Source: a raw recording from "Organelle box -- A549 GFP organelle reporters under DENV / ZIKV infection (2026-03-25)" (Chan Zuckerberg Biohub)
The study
Live A549 human lung adenocarcinoma cells, each well carrying one GFP-tagged marker (NPM1, H2BC21, ACTB, SLC3A2 or G3BP1), were imaged in 3D every 6 h on a spinning-disk confocal, in two uninfected wells, a Dengue-virus well and a Zika-virus well.

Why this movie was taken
It is one of 9 Dengue fields (well C5) with GFP-G3BP1, a marker for stress granules; the collection allows organelle markers to be compared across conditions. It was not chosen for what it shows and may be uneventful. Left: GFP, a maximum projection that may not span the whole cell depth, gamma 0.7, fixed contrast; the brightest parts can saturate. Right: label-free phase, one plane, reconstructed from brightfield. No channel shows which cells are infected. Four frames, at 0, 6, 12 and 18 h after the first; filming began a few hours after virus was added, exact delay and dose not given. 0.353 µm per pixel. Cells can move, divide or detach unseen between frames. Bleaching, drift and focus are uncorrected; fields of one well may overlap and are not independent replicates.

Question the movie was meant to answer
Does the distribution or brightness of GFP-G3BP1, or the shape and number of the cells, change over 18 h in the Dengue-virus well, and does any change differ from that in uninfected wells?

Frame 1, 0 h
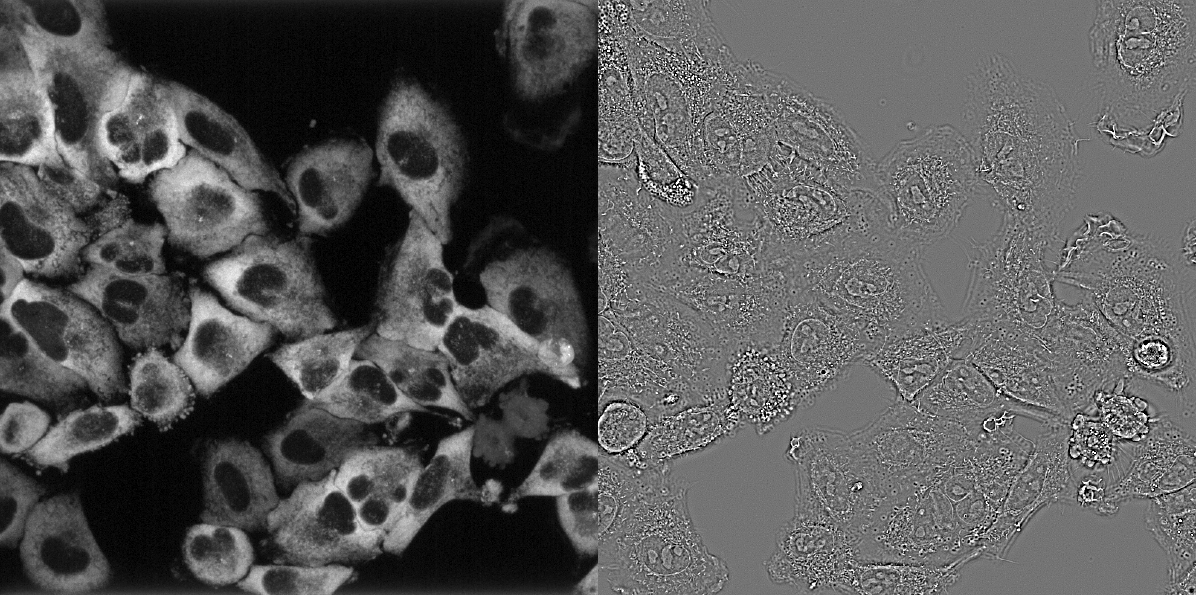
These A549 lung epithelial cells carry GFP-tagged G3BP1, an RNA-binding protein that normally stays dispersed in the cytoplasm. Known stress pathways, such as eIF2α phosphorylation by PKR when it senses double-stranded RNA, stall translation initiation. The ribosome-free mRNA this releases lets G3BP1 condense with it into stress granules. Dengue replicates its RNA on remodelled ER membranes and could trigger this response, but in other work flaviviruses often suppress granule assembly, and dengue noncoding RNA can bind G3BP1. A lack of granules would therefore not mean a lack of infection.

At this first time point, a few hours after virus was added, the cells look largely unstressed by this measure: G3BP1 fills the cytoplasm almost evenly and is largely excluded from the nuclei. A few cells have tiny bright specks beside or over the nucleus, too sparse and small to call stress granules; they could be small condensates or autofluorescent vesicles. G3BP1 level varies between neighbours, probably reflecting expression and cell thickness. Most cells are spread and touching, several with lobed or multiple nuclei. A few are rounded, one fringed with blebs. One cell appears to be finishing division: two rounded, blebbing halves lie joined side by side on retraction fibres, and dim G3BP1 fills each except for a small darker core, probably condensed chromosomes. Blebbing alone could also mean dying cells. A compact, bright round body nearby, with no normal nucleus, is more likely a dead cell, and one such loss cannot be pinned on the virus.

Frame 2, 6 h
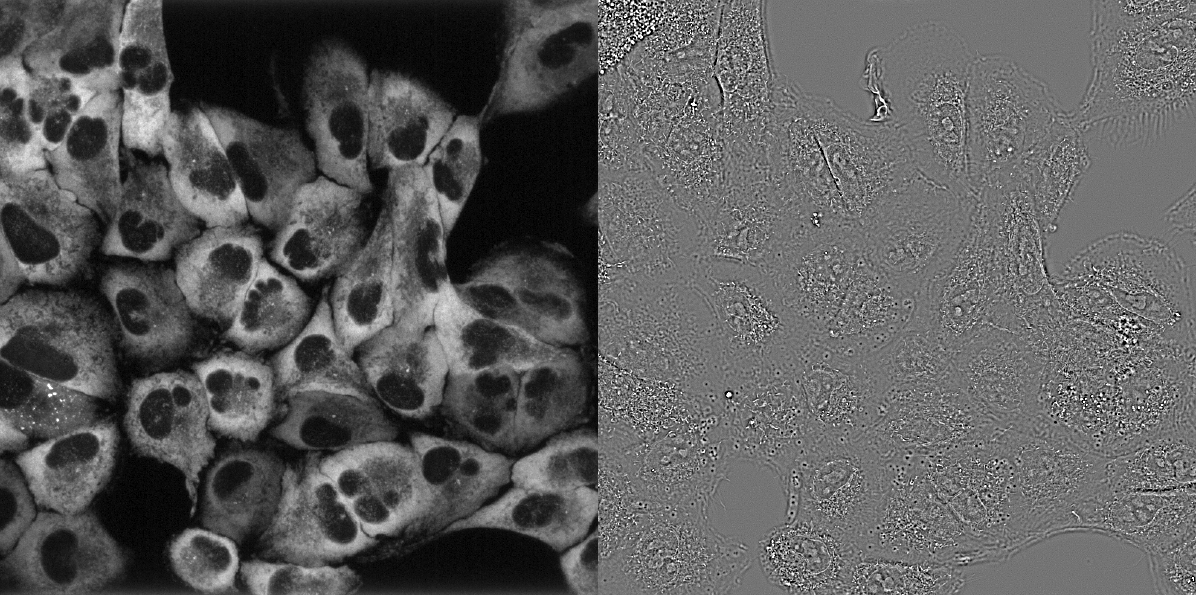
One cell, wedged between larger neighbours near the field's left edge, now holds a cluster of bright G3BP1 spots, mostly about 0.6-1.3 µm across and up to about 1.6 µm, in otherwise fairly dim cytoplasm. Their size and number fit stress granules better than the sparse specks seen earlier, so this cell may have stalled translation, perhaps through PKR sensing viral RNA. Other stress, protein aggregates or autofluorescent lysosomes would look similar, and nothing shows that the cell is infected. Its neighbours keep G3BP1 dispersed, with only the occasional fine speck, so the response, if real, is not shared across the field.

The population is viable and growing: cells have spread or moved into the central gaps, and the covered area has risen from about 65% to 78% of the field. Close to where the joined, blebbing pair lay, two spread cells now share a straight border, both with the same dim G3BP1 the pair had. They are probably its daughters, which supports a division rather than a death. Their nuclei have already re-formed and exclude G3BP1, but they are lobed, and one cell has a second nuclear mass and a small satellite nucleus, as unequal chromosome segregation can leave. Such lobing was common at 0 h, so it is not clearly a virus effect. The bright round dead-looking body is no longer present.

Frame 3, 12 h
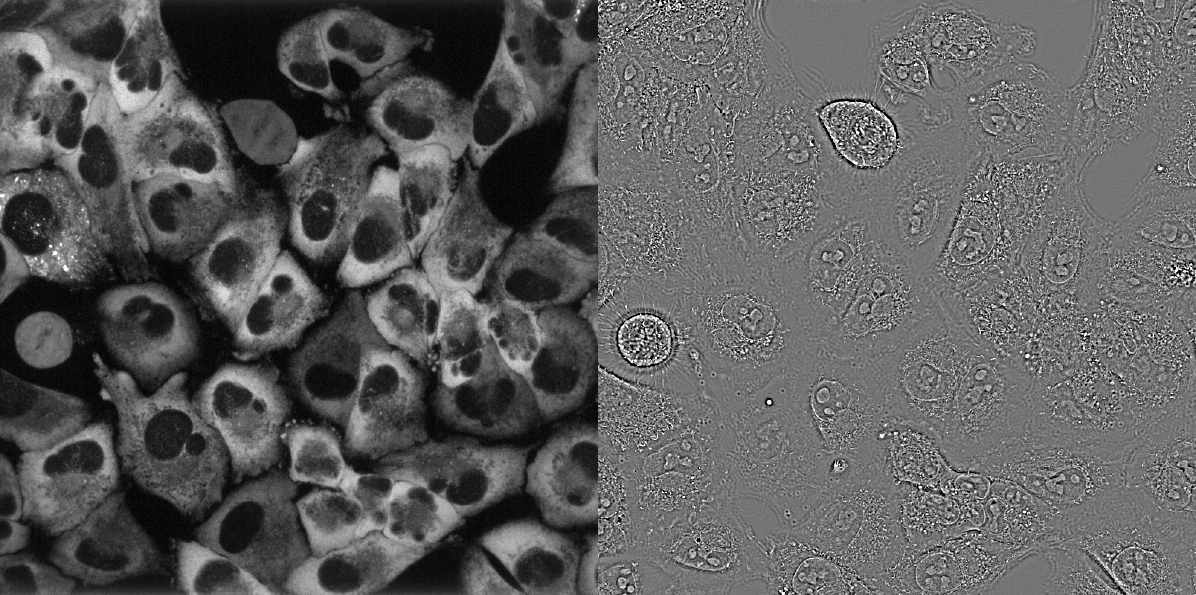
The population is still cycling. Two cells have rounded up, and GFP-G3BP1 now fills each one with no dark nucleus excluded, as expected once the nuclear envelope breaks down. The smaller, rounder cell has a single dark bar across its middle, probably a metaphase plate, and retraction fibres fringe it. The larger has two parallel dark bands about 6-7 µm apart, probably chromosome sets separating in anaphase. Both are therefore dividing rather than dying. Clusters of small, bright cells with lobed nuclei and beaded edges could be daughters still respreading, or compact multinucleate or stressed, blebbing cells like some present since 0 h.

G3BP1 remains dispersed in most cells, but a large cell near the left edge now carries many bright spots of mixed size, up to about 1.5 µm, scattered through its cytoplasm. It lies where a large cell with almost even G3BP1 sat at 6 h, so it is probably a new responder. A further cell, cut off by the field's edge at the far top corner, also shows a row of bright spots. The earlier spotted cell is no longer identifiable; it may have moved, divided or dissolved its spots. Stress-granule-like spots are therefore appearing in isolated cells, not spreading across the sheet, and neither infection nor a dengue-specific cause is shown.

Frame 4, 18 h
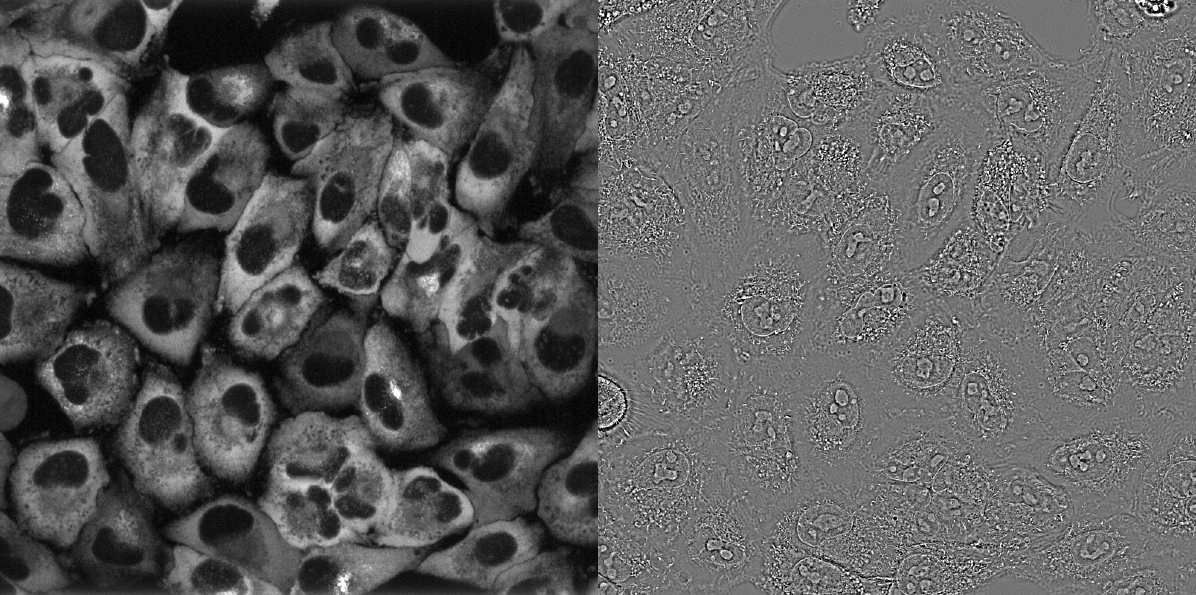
Scattered G3BP1 spots have largely given way to a different pattern. Where the heavily spotted cell sat at 12 h, a cell with a lobed nucleus now has only fine specks. If it is the same cell, its condensates have mostly dissolved, as stress granules can when translation recovers, but its nucleus was round before and it may have moved or detached. A smaller cell further along the left side, also with a lobed nucleus, has many fine bright grains throughout its cytoplasm; it could be a new responder or the earlier one displaced.

About ten scattered cells now concentrate G3BP1 in a bright patch beside the nucleus, often in a nuclear notch, a pattern faint or absent at 12 h. In the clearest cells the patch is about twice as bright as the surrounding cytoplasm and is granular, resolving into packed spots, so locally thicker cytoplasm is a poor explanation there, though it may account for the faintest, smoothest ones. Dengue replicates on perinuclear ER, and in Zika-infected Huh7 cells G3BP1 colocalises with double-stranded RNA (PMC6613768), so this could be G3BP1 gathering near viral RNA. Aggregated protein would look similar, and infection remains unproven.

The sheet persists, covering about 86% of the field, and has partly filled its gaps. The cell in apparent anaphase at 12 h is no longer rounded, but no daughter pair can be assigned to it; another rounded cell lies at the left edge. Four uninfected fields at 18 h show fine specks and one cell with a compact bright patch, but no comparable set of patches.

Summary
G3BP1 normally disperses in the cytoplasm and condenses with mRNA into stress granules when translation initiation stalls. Dengue RNA can trigger that response through PKR, though flaviviruses often suppress it, so diffuse G3BP1 does not rule out infection. At 0 h nearly all cells held G3BP1 dispersed and outside the nucleus. At 6 h one cell contained stress-granule-like spots, mostly 0.6-1.3 µm across, and at 12 h a larger cell near the left edge was heavily spotted and another at the field's edge carried a few, while most neighbours stayed diffuse. By 18 h such large scattered spots were scarce, although one cell was full of fine grains. A cell in the later responder's position had only fine specks, consistent with granule dissolution if it is the same cell. About ten other cells now concentrated G3BP1 in one granular patch beside the nucleus. The sheet remained viable and kept dividing: a blebbing pair at 0 h was followed by two adjoining, dim, probable daughters at 6 h, and two rounded cells at 12 h looked like metaphase and anaphase, with G3BP1 throughout. A single compact round body at 0 h was the clearest sign of death.

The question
Mostly answered for this field, only partly for dengue. G3BP1 distribution changed in a minority of cells: isolated spotted cells at 6 and 12 h, then juxtanuclear patches at 18 h. Median brightness of the cell-covered area fell by roughly a tenth; bleaching, and flattening as cells spread, could contribute. Covered area rose from about 65% to 86%, with no widespread rounding or loss.

Four uninfected fields from two wells, compared over the same times, had no dense cluster of bright spots in any of 16 frames, only fine specks, and just one clear bright juxtanuclear patch at 18 h. Another field of the same dengue well had several cells with bright, round droplets at 12 and 18 h, and juxtanuclear patches at 18 h. The G3BP1 changes therefore do differ from the uninfected fields examined. Brightness also fell slightly in the second dengue field, but was about steady or rose in the uninfected ones. Gap filling, mitosis and lobed nuclei occurred in uninfected wells too. Because this is one dengue well, its fields are not independent and infection is unmarked, a dengue cause is plausible but not shown.

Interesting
1. Juxtanuclear G3BP1 patches, 18 h. They often sit in a nuclear notch, where the centrosome commonly lies, and the clearest are granular and about twice as bright as nearby cytoplasm. They could be G3BP1 near viral replication membranes, as seen with Zika (PMC6613768), or aggresome-like aggregates; thick cytoplasm could explain only the faintest. I am confident they are present, but unsure of their cause. Test: stain dsRNA or NS3, pericentrin, TIA1 and p62, with mock-infected controls.

2. Asynchronous condensates, 6-12 h. Isolated responders could reflect infection timing or cycling stress granules, which hepatitis C virus causes in interferon-treated Huh7 cells (PMC4996823). Here spots seem to be lost within 6 h, but in the second dengue field what looks like the same binucleate cell has droplets at both 12 and 18 h, so not all are brief. My confidence in cycling is low, because few cells can be followed across 6 h. Test: image every 10 min with a viral reporter, then add cycloheximide, which should dissolve true stress granules.

3. Lobed or multiple nuclei, 0-18 h. They are common from the start and in the uninfected wells, so they are not a dengue effect; the line may have segregation or cytokinesis defects. The probable daughters at 6 h already had lobed nuclei, one with a satellite nucleus. Also, the rounded cell at the left edge at 18 h might be the metaphase-like one nearby at 12 h, suggesting delayed mitosis; this is speculative. Test: frequent imaging with a histone marker, comparing mock wells and parental A549.

